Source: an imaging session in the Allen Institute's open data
# The layer 6 feedback network can pulse at 4 Hz in stillness and reports a film best during running

For its first ten minutes under the microscope this mouse sat almost motionless. About five times a minute, often just after a small fidget, the network of neurons that carries feedback from its visual cortex to its thalamus broke into a second of rhythmic pulsing, at close to four beats per second. Then the mouse began to run, and the pulsing vanished. During running, individual neurons picked out their own few seconds of a film, and responded nearly twice as strongly as they did to the same scenes in later pauses.

Something else happened in the second half of the session. The cells stayed fairly bright, but their calcium signals dwindled to about a quarter of their earlier size. The loss followed the outline of the square scanned by the laser, so the imaging itself probably caused it. What looks like habituation to a repeated film in these cells is, at least in part, something else.

## The cells and the experiment

Visual signals reach the primary visual cortex through the lateral geniculate nucleus of the thalamus. Corticothalamic neurons in layer 6, the deepest cortical layer, send a projection back. Other work has shown that they excite thalamic relay cells directly and inhibit them indirectly, through the thalamic reticular nucleus. They are known for low firing rates and sharp tuning (Vélez-Fort et al., 2014), and their activity depends on behavioural state in varied ways (Augustinaite and Kuhn, 2020). Suppressing their feedback during films lowers the gain of geniculate responses and makes relay cells fire more in bursts (Spacek et al., 2022).

Here the Ntsr1-Cre line placed the calcium indicator jGCaMP8s in these neurons, in a female mouse nearly eight months old. A two-photon microscope scanned six planes of primary visual cortex, each 400 µm square, 14 times a second for 77 minutes. The three deep planes held 149 distinct cell bodies, once likely duplicates were counted as one. Their logged depths, 395 to 445 µm, are shallow for layer 6, so their identity rests on the genetic label. Three planes at 50 to 100 µm showed a mesh of fine processes whose signals were too weak to interpret safely.

Two signals appear below. One is the activity of single cell bodies, over and above their surroundings. The other is the pooled glow of the deep neuropil, the labelled dendrites, axons and out-of-focus cells that lie between them.

The mouse had no task. It watched 55 film clips once each and, from minute 26 to minute 53, one 81-second film 20 times in a row. It was free to run on a disc and did so for 73% of the session, at a median of 42 cm/s. After the opening rest, its other long pauses fell in the middle of the repeated film. The same scenes were therefore seen both running and still, within minutes of each other.

## Stillness can release a 4 Hz rhythm

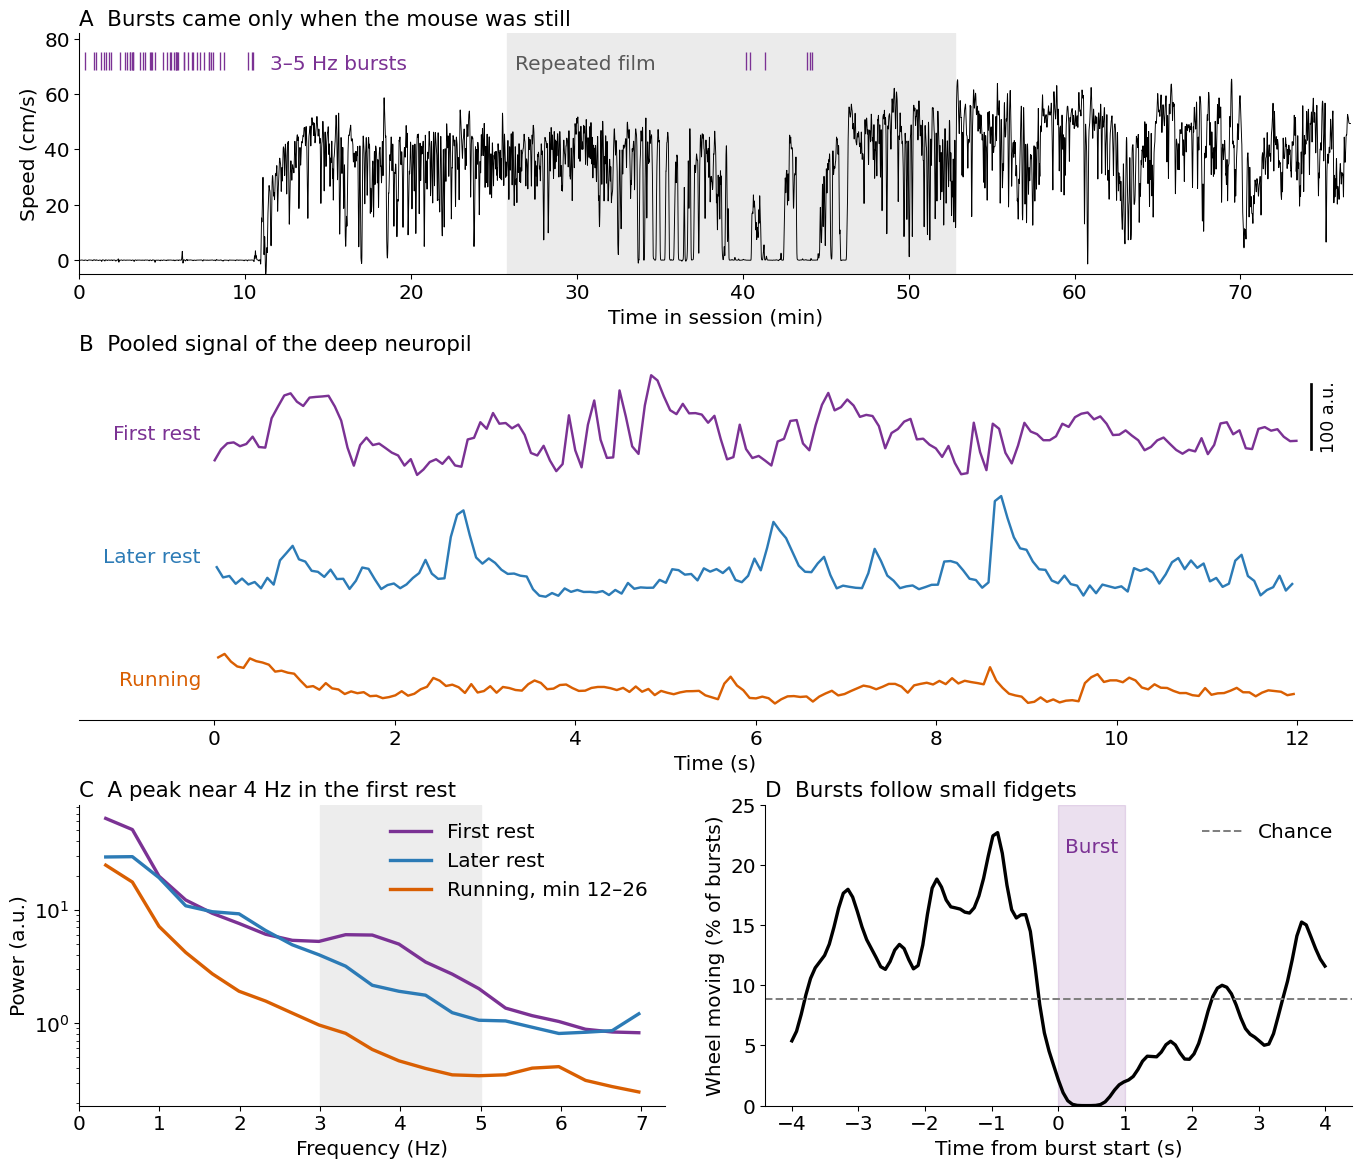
During the opening rest the deep neuropil produced 49 bursts of rhythmic activity, 4.7 per minute. A typical burst lasted 1.0 s at 3.8 Hz, so it held only about four beats. Power between 3 and 5 Hz was about eight times that in the running period that followed. Not one burst occurred in 30 minutes of steady running up to the end of the repeated film, or in any running afterwards. The beat appeared in all three deep planes and right across the field.

Bursts tended to begin just after a movement ended. Even while resting, the mouse nudged the disc now and then. Such a fidget occurred in the two seconds before 67% of bursts, against 41% for randomly shifted times (p < 0.01). During the bursts the disc moved only 0.4% of the time, against 9% for that rest as a whole. Shaking of the brain is thus an unlikely source. It would also be expected to brighten some patches and dim others, whereas all patches rose and fell together. Changes of clip did not set the bursts off: only one of the 49 began within two seconds after one.

Two observations limit this picture. First, stillness was not always enough. In the mid-session pauses, bursts came only 1.1 times per minute, and the spectrum had no 4 Hz peak. The neuropil instead produced sharp, irregular surges. The two rests may have been different states of arousal, although the films and the time under the laser also differed.

Second, the rhythm was barely visible in individual cell bodies. Only 8 of the 149 followed it detectably, all in step with the neuropil. Thin processes may track fast changes better than cell bodies do, each cell may fire on only a few beats, or subtracting the surrounding glow may hide a shared beat. The recording cannot tell these apart.

Brief 3–5 Hz oscillations are known in mouse visual cortex. They reduce the responsiveness of cortical neurons (Einstein et al., 2017) and have been tied to the loop between thalamus and cortex (Nestvogel and McCormick, 2022). This session shows a matching rhythm in the calcium signal of the loop's descending limb. A plausible mechanism is that relay cells lose depolarising drive when a movement ends, and slip into cycles of inhibition and rebound firing that entrain the cortex. The thalamus was not recorded, so whether layer 6 leads or follows remains open.

## Each cell answers to a few seconds of the film

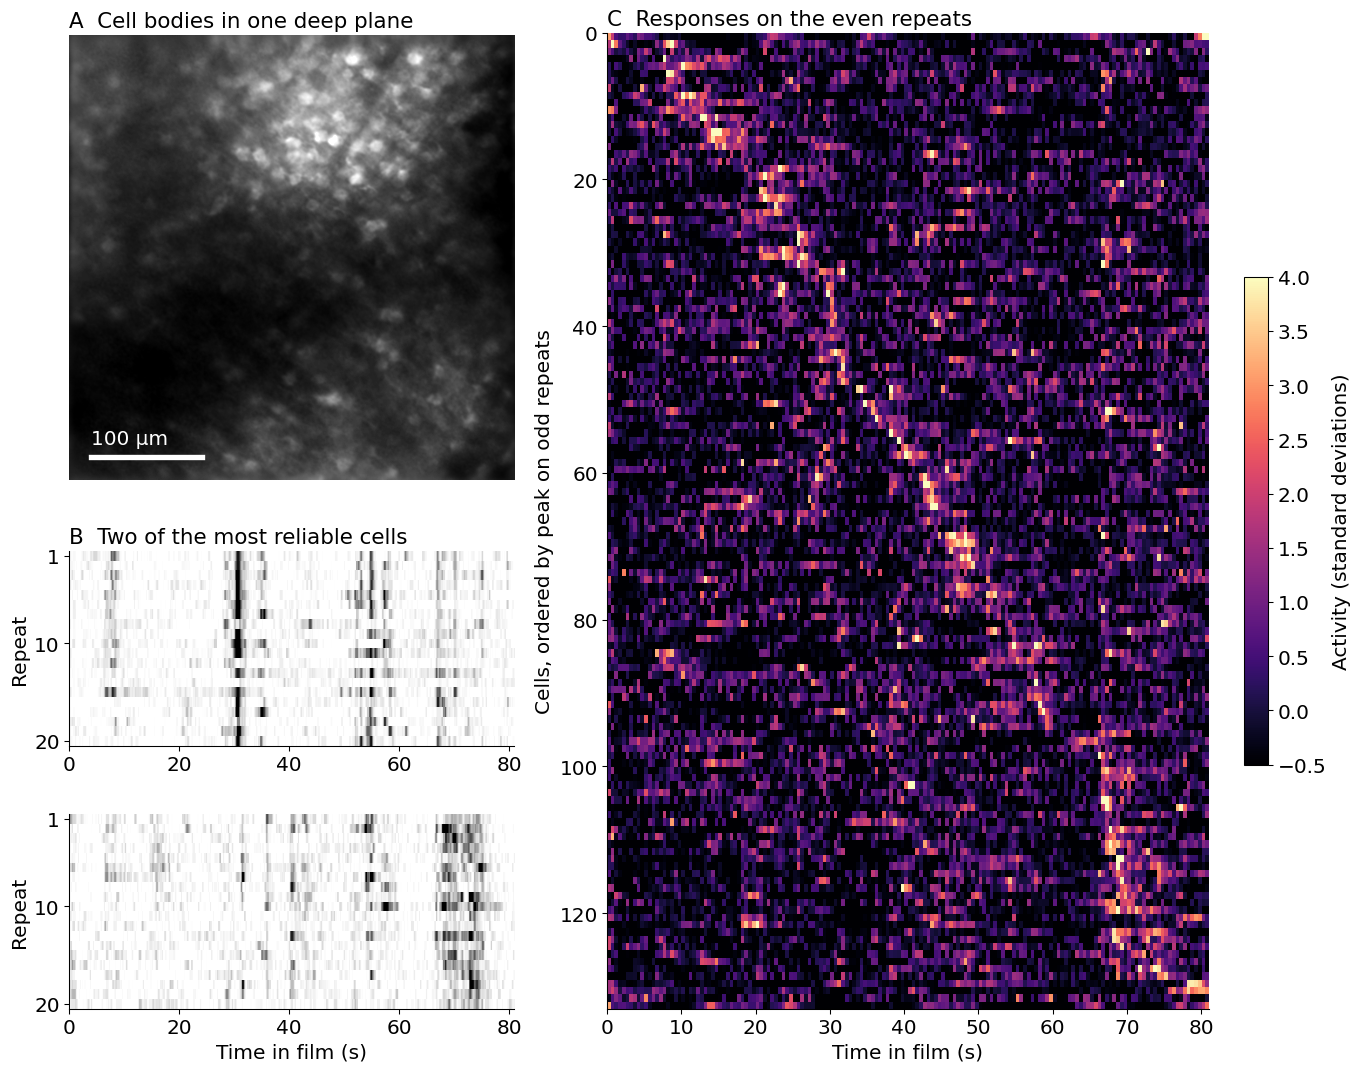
Despite their reputation for silence, most of these cells were visually driven. Of the 149, 133 (89%) repeated their time course across showings more closely than time-shifted versions of their own activity did (p < 0.01). The count hardly changed when the pooled neuropil signal was discounted (132) or running speed was discounted (133). Only cells bright enough to be outlined are included, so the true fraction may be lower.

Single showings were noisy. The median correlation between two showings was 0.08, and the best cell reached 0.44. Brighter cells were more reliable, so much of that noise is optical. Seventy cells exceeded 0.1, and these are called the reliable cells below.

A typical reliable cell stayed above half its peak response for just 3.5 of the film's 81 seconds. Different cells chose different moments, and together their peaks covered nearly the whole film. The average responses of two reliable cells correlated at only 0.07. Cells 30 to 60 µm apart were no more alike than cells over 120 µm apart. From one showing, the population identified which of the 81 seconds was on the screen 58% of the time, where chance is 1.2%.

The population was also quick. The neuropil brightened at 48 of 55 clip changes, with a rise that came roughly 50 ms after the screen changed.

Sharp tuning combined with a high firing threshold would give this pattern, with each cell responding only when the right feature crosses its receptive field. The film's images were not available, so those features are unknown. The feedback evidently carries detailed information about the current scene.

## Running nearly doubles the response

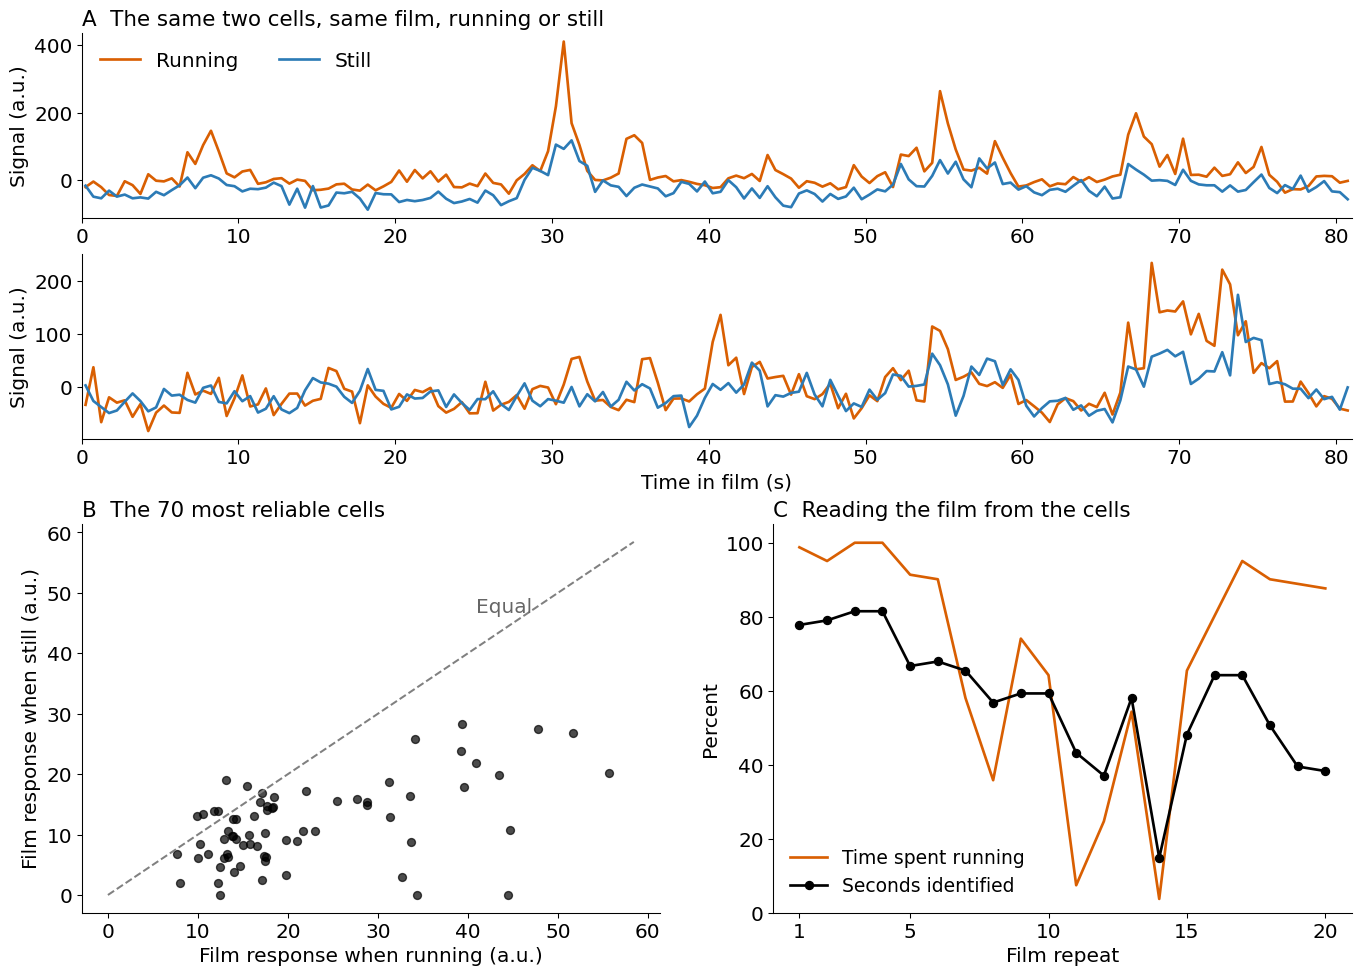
In showings 7 to 16 the mouse alternated between running and standing, giving about six minutes of each. For the same moments of the film, the response at rest was 55% of its size during running (95% interval across cells, 49–61%). Size here means the repeatable rise and fall of a cell's signal over the film. Shifting the running record in time never gave a value below 74%. Of the 70 reliable cells, 64 responded more strongly during running.

The cells largely kept their preferred moments. Their response patterns in the two states correlated at 0.82 once measurement noise was allowed for. Running mainly amplified an existing pattern.

Mean activity rose with running in 82 of the 149 cells and fell in 10. Up to a dozen or so decreases could arise by chance, so there is no firm evidence here for a separate group that prefers rest. Large calcium transients occurred 0.75 times per cell per minute during running and 0.26 times in these pauses.

The population's report of the film improved accordingly. It identified the correct second 71% of the time during running and 29% at rest. Part of that gap could arise because most of the reference showings were seen while running. But when each state was read against an equally small sample of its own showings, running still won, 37% to 11%.

Slow decline cannot explain the difference, because the running and resting samples were centred on the same point in the session. Brain motion would not be expected to enlarge each cell's own particular peaks. The effect also survived discounting the neuropil. Running cannot, however, be separated from the arousal and eye movements that accompany it, since no pupil or gaze measurements were available.

The opening rest, with different clips, showed no such quietening. Cells then produced 1.0 large transient per minute, against 0.6 in the running that followed. They were also brighter, and relative to brightness their fluctuations were about equal in the two periods. The halving is established only for the mid-session pauses.

Acetylcholine is a likely contributor to the enhancement. It rises with arousal, and it facilitates layer 6 corticothalamic cells in rats (Yang et al., 2020). A small depolarisation of cells that sit well below threshold would enlarge their responses while preserving their preferences. Stronger input from the thalamus could do the same, because running boosts geniculate responses to films even when cortical feedback is suppressed (Spacek et al., 2022). During the repeated film, the thalamus presumably received a stronger and more informative return signal when the animal ran.

## Some scenes push cells below their usual level

Twenty-eight cells (19%) had a moment in the film at which they dipped below their usual level, found in half of the showings and confirmed in the other half. One or two would be expected by chance. Bright surroundings can create false dips, and 17 cells (11%) passed stricter checks against that. The same test found a confirmed peak in 72 cells.

The dips were shallow, typically about 40% of the size of the same cell's peak. Roughly 70% of the dipping cells also had a confirmed peak. Suppression was therefore mostly one part of a cell's response. Individual dips were scattered through the film. There were also shared lulls: one to three seconds after the film restarted, for example, the neuropil fell below its usual level on all 20 showings.

A cell can only dip if it has ongoing activity to lose, so some of these neurons were probably firing between their large transients. Local inhibition recruited by a non-preferred scene could remove that activity. So could a simple loss of excitation during a featureless stretch. The session had almost no blank screen against which to decide.

## Cells with similar preferences fluctuate together, weakly

During running, the reliable cells shared little of their variation from one showing to the next. Their departures from their own average responses correlated at 0.02, or about 0.06 allowing for optical noise, which made up three quarters of the variability. The strongest shared pattern accounted for 4% of the total, against up to 2.4% by chance. The removal of background light also pushes these figures down.

The little that was shared had structure. The 47 pairs with clearly similar film responses had correlated fluctuations of 0.055, against 0.009 for pairs with opposed responses, with similarity judged on separate showings. Pairs that responded alike to the repeated film also tended to be active together during the different clips shown earlier (rank correlation 0.50). These partnerships thus carried over to new scenes. All the pairs were more than 30 µm apart, which makes spill of light between them unlikely.

The cells formed loose, overlapping sets scattered through the field. Common input from similarly tuned neurons is the simplest explanation. In the mid-session pauses, pairwise correlations stayed near 0.02, but the neuropil's fast fluctuations unrelated to the film grew by half.

## The signals faded where the laser scanned

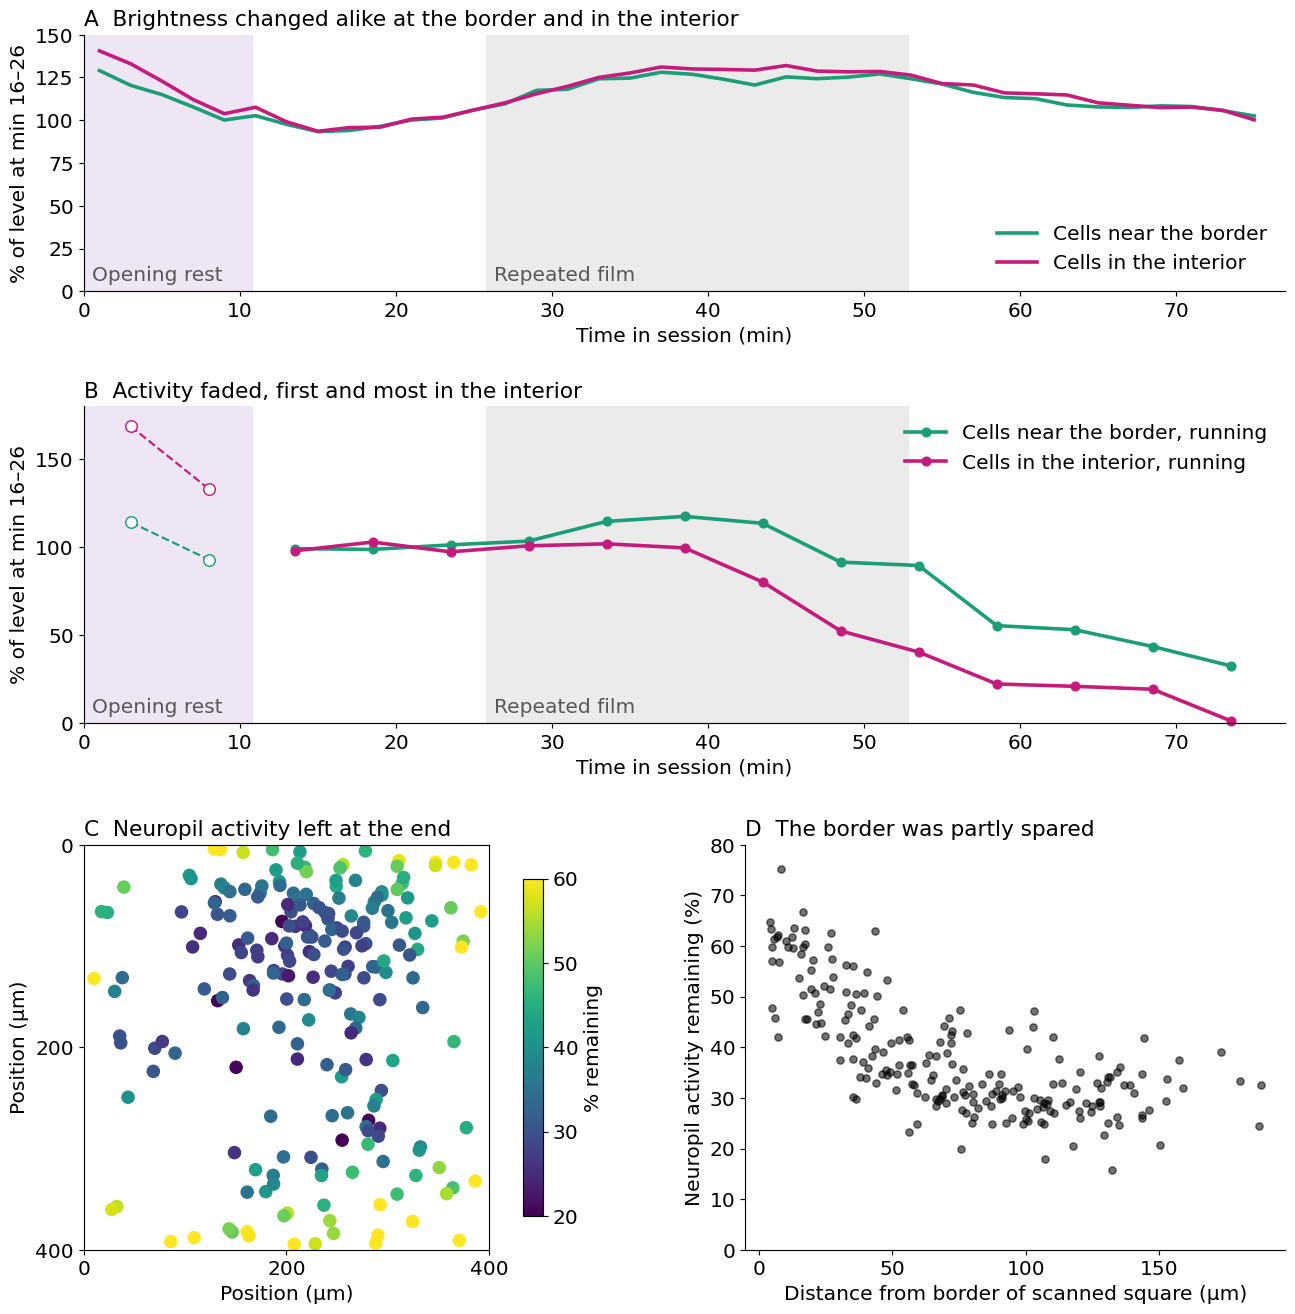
From about minute 40, the cells' calcium fluctuations began to shrink. By the last ten minutes they were 27% of their size in minutes 16 to 26. Both periods consisted of clips shown once, and the mouse was running at nearly the same speed, 40 cm/s early and 42 cm/s late. All 70 reliable cells declined. During running, 102 cells produced at least one large transient in the early period, and only 11 did in the late one.

The cells had not simply bleached or left the focal plane. Their brightness above background fell by 30% in the first quarter of an hour, largely recovered by minute 40 and then fell again, ending 5% above its level in minutes 16 to 26. The deep planes drifted only 3 to 8 µm, less than the width of a cell body.

The strongest clue is where the loss occurred. Cell bodies within 40 µm of the border of the scanned square kept 42% of their activity. Those more than 80 µm inside kept about 10%, although brightness changed alike in both groups. The neuropil showed the same gradient, keeping 50% at the border and 27% in the interior, and it was partly spared along all four sides. Neither boredom, fatigue nor familiarity with a film should respect the edges of a microscope's field.

The imaging light is the probable cause, but the mechanism is a guess. Sustained two-photon illumination can heat and injure cortex (Podgorski and Ranganathan, 2016). Alternatively, light may have made the indicator less responsive, with fresh indicator diffusing in from unscanned branches near the border. In that case the neurons could have gone on firing normally. The recording establishes a loss of calcium signal and leaves open whether spiking was lost.

## Preferences outlasted response strength

The fade overlapped the second half of the repeated film. The first four and last four showings were 22 minutes apart, and both were seen mostly while running. Between them, responses fell to 64% of their initial size, and identification of the correct second fell from 80% to 48%.

The shape of each cell's response held up better. Allowing for noise, the first four showings matched showings 5, 6, 9 and 10 essentially perfectly. They matched the last four at a correlation of 0.73. A reliable cell's single largest peak stayed within a second of its original position in 33% of cases, against 4% by chance. Weaker signals alone, with unchanged preferences, would give 33 to 44%. Response patterns were stable at first and then changed moderately.

The loss of strength also followed the scanned square. Border cells kept 80% of their response size and interior cells 48%. Their pattern correlations leaned the same way, 0.80 against 0.63, but that gap is uncertain. Some real adaptation or drift may be present, but this session cannot separate it from the effect of the light. The enhancement by running, in contrast, was about the same at the border and in the interior, with resting responses at 52% and 57% of running ones.

## What this mouse suggests

These results come from one field in one animal. During running, its corticothalamic cells responded strongly and selectively, with little shared variation, each marking particular scenes. Stillness took two forms. In the opening rest the cells were about as active as in running, and the network broke into brief 4 Hz bursts. In the later pauses the rhythm was rare, irregular surges appeared, and the cells expressed their preferences at about half strength. A reasonable guess is that during running the cortex adjusts thalamic transmission scene by scene, and that in stillness the loop falls back partly on its own internal dynamics.

